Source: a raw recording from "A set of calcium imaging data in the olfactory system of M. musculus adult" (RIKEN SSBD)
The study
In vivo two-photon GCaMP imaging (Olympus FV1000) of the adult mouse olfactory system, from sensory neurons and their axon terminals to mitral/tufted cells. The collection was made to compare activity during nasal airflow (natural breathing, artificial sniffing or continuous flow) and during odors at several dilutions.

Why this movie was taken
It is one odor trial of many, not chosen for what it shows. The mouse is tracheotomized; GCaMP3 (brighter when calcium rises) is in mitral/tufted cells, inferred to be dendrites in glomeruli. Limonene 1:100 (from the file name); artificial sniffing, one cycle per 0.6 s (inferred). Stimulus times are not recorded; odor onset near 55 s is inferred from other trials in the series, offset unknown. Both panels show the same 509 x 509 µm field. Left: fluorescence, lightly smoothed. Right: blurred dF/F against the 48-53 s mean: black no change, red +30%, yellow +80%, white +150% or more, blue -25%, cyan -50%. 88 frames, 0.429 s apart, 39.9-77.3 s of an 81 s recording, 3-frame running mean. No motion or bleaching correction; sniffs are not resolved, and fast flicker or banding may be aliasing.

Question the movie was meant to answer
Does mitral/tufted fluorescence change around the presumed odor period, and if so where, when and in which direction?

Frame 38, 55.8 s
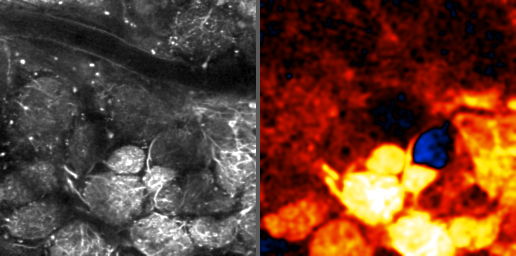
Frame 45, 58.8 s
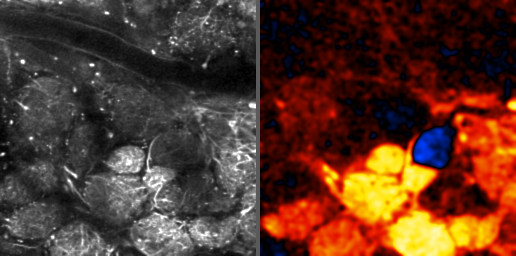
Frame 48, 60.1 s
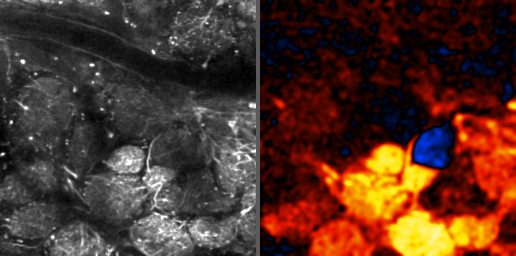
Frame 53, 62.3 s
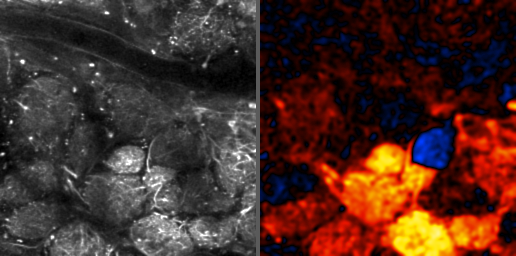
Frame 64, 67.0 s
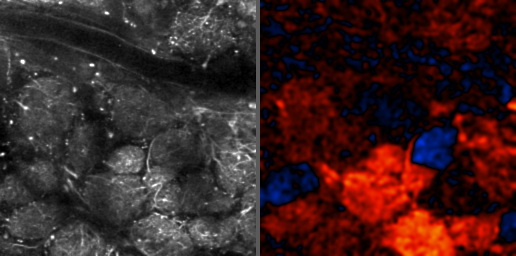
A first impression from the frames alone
One tuft is held at a constant suppression while its excited neighbours decline, and is released when they collapse. Seen: this tuft falls with sharp borders about half a second after its neighbours jump, and stays near 15% below reference until about 66 s. Over the same period the large glomerulus loses more than half of its rise. The suppressed tuft starts to recover in the same frame as the shared collapse. Inference: suppression that does not track its neighbours' calcium suggests a saturated, gated or floor-limited process. Its inhibition may come from the least-adapting glomeruli, or the odor may silence its own sensory input. Suppressed mitral/tufted glomeruli are already known, so the unusual part is the flat time course.

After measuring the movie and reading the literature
One glomerulus stays dim while its neighbours fade
In three of three limonene trials in one mouse, a single odor-processing unit among brightening neighbours dims by about a fifth to a quarter and stays there until the response ends, while its sniff-driven flicker shrinks but does not disappear; why it stays level was not tested.

Missing tests first: these movies contain no sensory-input imaging, receptor block, airflow-off period, blank or other dose. The cause of the suppression, and the reason for its constancy, are therefore untested.

What is seen is solid but narrow: one glomerulus, three of three trials, one field. When its neighbours brighten near 55 s, this glomerulus darkens across its whole area with sharp borders, by 24%, 23% and 22%. It stays level: all three plateau slopes have intervals that include zero. Over that time the neighbours keep from about a third to about 70% of their early rise. It recovers when they collapse, half-recovery lagging by 0.5-0.7 s. The first reader's observation is right, with a low depth estimate; the half-second onset lag appears in one trial and is shorter in another.

The reader inferred a saturated, gated or floor-limited process. The sniff rhythm offers a test. A 0.6 s sniff sampled every 0.43 s appears at 0.66 Hz, and before odor this glomerulus has the strongest such rhythm in the field in three of three trials. During odor the rhythm drops to roughly 35-60% of its earlier size while it more than doubles in central and wedge neighbours, then returns. So ongoing airflow-driven activity is reduced. It is not abolished: the remaining rhythm is as large in the centre as at the edge, which leaked neighbour light would not give. That result goes against complete silence, the simplest floor account, which I now put at about 15%. It also weakens the idea that stray light hides a recovery, although up to a fifth is not excluded. A steady, partial suppression remains the best description (about 60%); saturated lateral inhibition and steady loss of input both fit.

Two more measurements limit the story. A left-hand glomerulus with nearly as strong a rhythm is not dimmed over the odor period, so strong rhythm does not by itself predict suppression. In one trial the broadband fluctuation fell little more than simple dimming predicts. Indicator nonlinearity might exaggerate both the flatness and the lost rhythm.

The nearest paper opened, PMC8059884, already shows suppressed mitral/tufted glomeruli with reduced glutamate input; PMC11908152 relates suppression to total excitation across doses. Left as new is only the level plateau beside fading neighbours with partial loss of rhythm. The probable source paper could not be opened and may plot this recording. I rate it a clear example of a known kind.

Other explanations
Causes (not exclusive).
1. Lateral inhibition from excited neighbours, saturated: ~35%. For: excited borders, near-coincident on and off. Against: plateau correlations with neighbours are weakly positive, 0.25-0.54 in L4 and L6; the non-responding glomerulus beside it is not suppressed.

2. Reduced sensory or external-tufted input: ~50%. For: PMC8059884 finds suppressed M/T calcium nearly always accompanied by reduced glutamate. No input was measured here.

Reasons for the flat course.
3. Strict floor, activity silenced: ~15%. Against: residual own rhythm in 3 of 3 trials.

4. Inhibition from the least-adapting glomeruli: ~15%. Against: the best retained (central, bottom) still fall to 62-72%, though their interneurons were not seen.

5. Neighbour light hiding a recovery: ~10% as the main reason. Against: rings deeper than 4 px are flat, residual rhythm is not edge-weighted, and the rhythm of the non-responding glomerulus barely rises in odor (0.0081 to 0.0097, 0.0084 to 0.0086, 0.0091 to 0.0087). For: leak is poorly constrained; a leak of 0.05 gives late/early 0.99, 0.98, 0.85 and 0.10 gives 0.93, 0.90, 0.81.

6. Motion, focus, bleaching, clipping: <3% (drift <=0.4 px; sharp borders and reversal).

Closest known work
Nearest: PMC8059884 (opened, passages read): suppressed M/T glomeruli below baseline during repeated inhalation, with matching loss of glutamate signal. Same phenomenon. Left as new: only the level ~10 s plateau beside fading neighbours and the partial loss of sniff rhythm, neither seen in the passages read.

PMC11908152 (opened, passages read): across odor doses, suppression scales with mean excitation and is fitted with a sigmoid. Differs: across doses, not within a response.

PMC6597857 (opened, passages read): detecting suppression depends on ongoing baseline activity; suppression to clean-air inhalation. Differs: single inhalations, cell level.

PMC13116878 (opened, passages read): glomerulus-specific basal activity, partly airflow-driven, permits graded decreases. Differs: slow ratio in awake mice.

PMC7335155 (opened, passages read): inhibitory responses in sensory terminals, mostly mixture antagonism.

PMC4219419 (opened, word search only): no relevant passage found. PMC6367436 (not opened; abstract): sparse lateral inhibition.

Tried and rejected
Complete silence as the explanation: rejected as the leading account after the ring test of residual rhythm. Strong rhythm as a predictor of suppression: contradicted by the left glomerulus. Broadband sd: fell 0.0308 to 0.0129, 0.0272 to 0.0165, 0.0275 to 0.0188, but L5 is close to the 0.0214 expected from dimming alone. Correction by the full leak needed to remove all residual rhythm: gives -0.48 to -0.60 early and -0.41 to -0.46 late, i.e. a recovery, but needs implausible leak. Phase test for leak: uninformative because phases matched before odor. Artefacts: clipping (0.1% at ceiling, 1% near zero) and drift too small.

Could processing produce it? The 3-frame mean smooths and delays transitions and cuts the 0.66 Hz alias to ~0.19 of its size, equally in all regions and periods, so it cannot create the selective drop or the plateau. The 48-53 s reference sets the percentages, not the shape. Indicator nonlinearity at low calcium could exaggerate the drop in rhythm and flatten deep suppression; untested. The excerpt ends at 77.3 s, so full recovery is not seen.

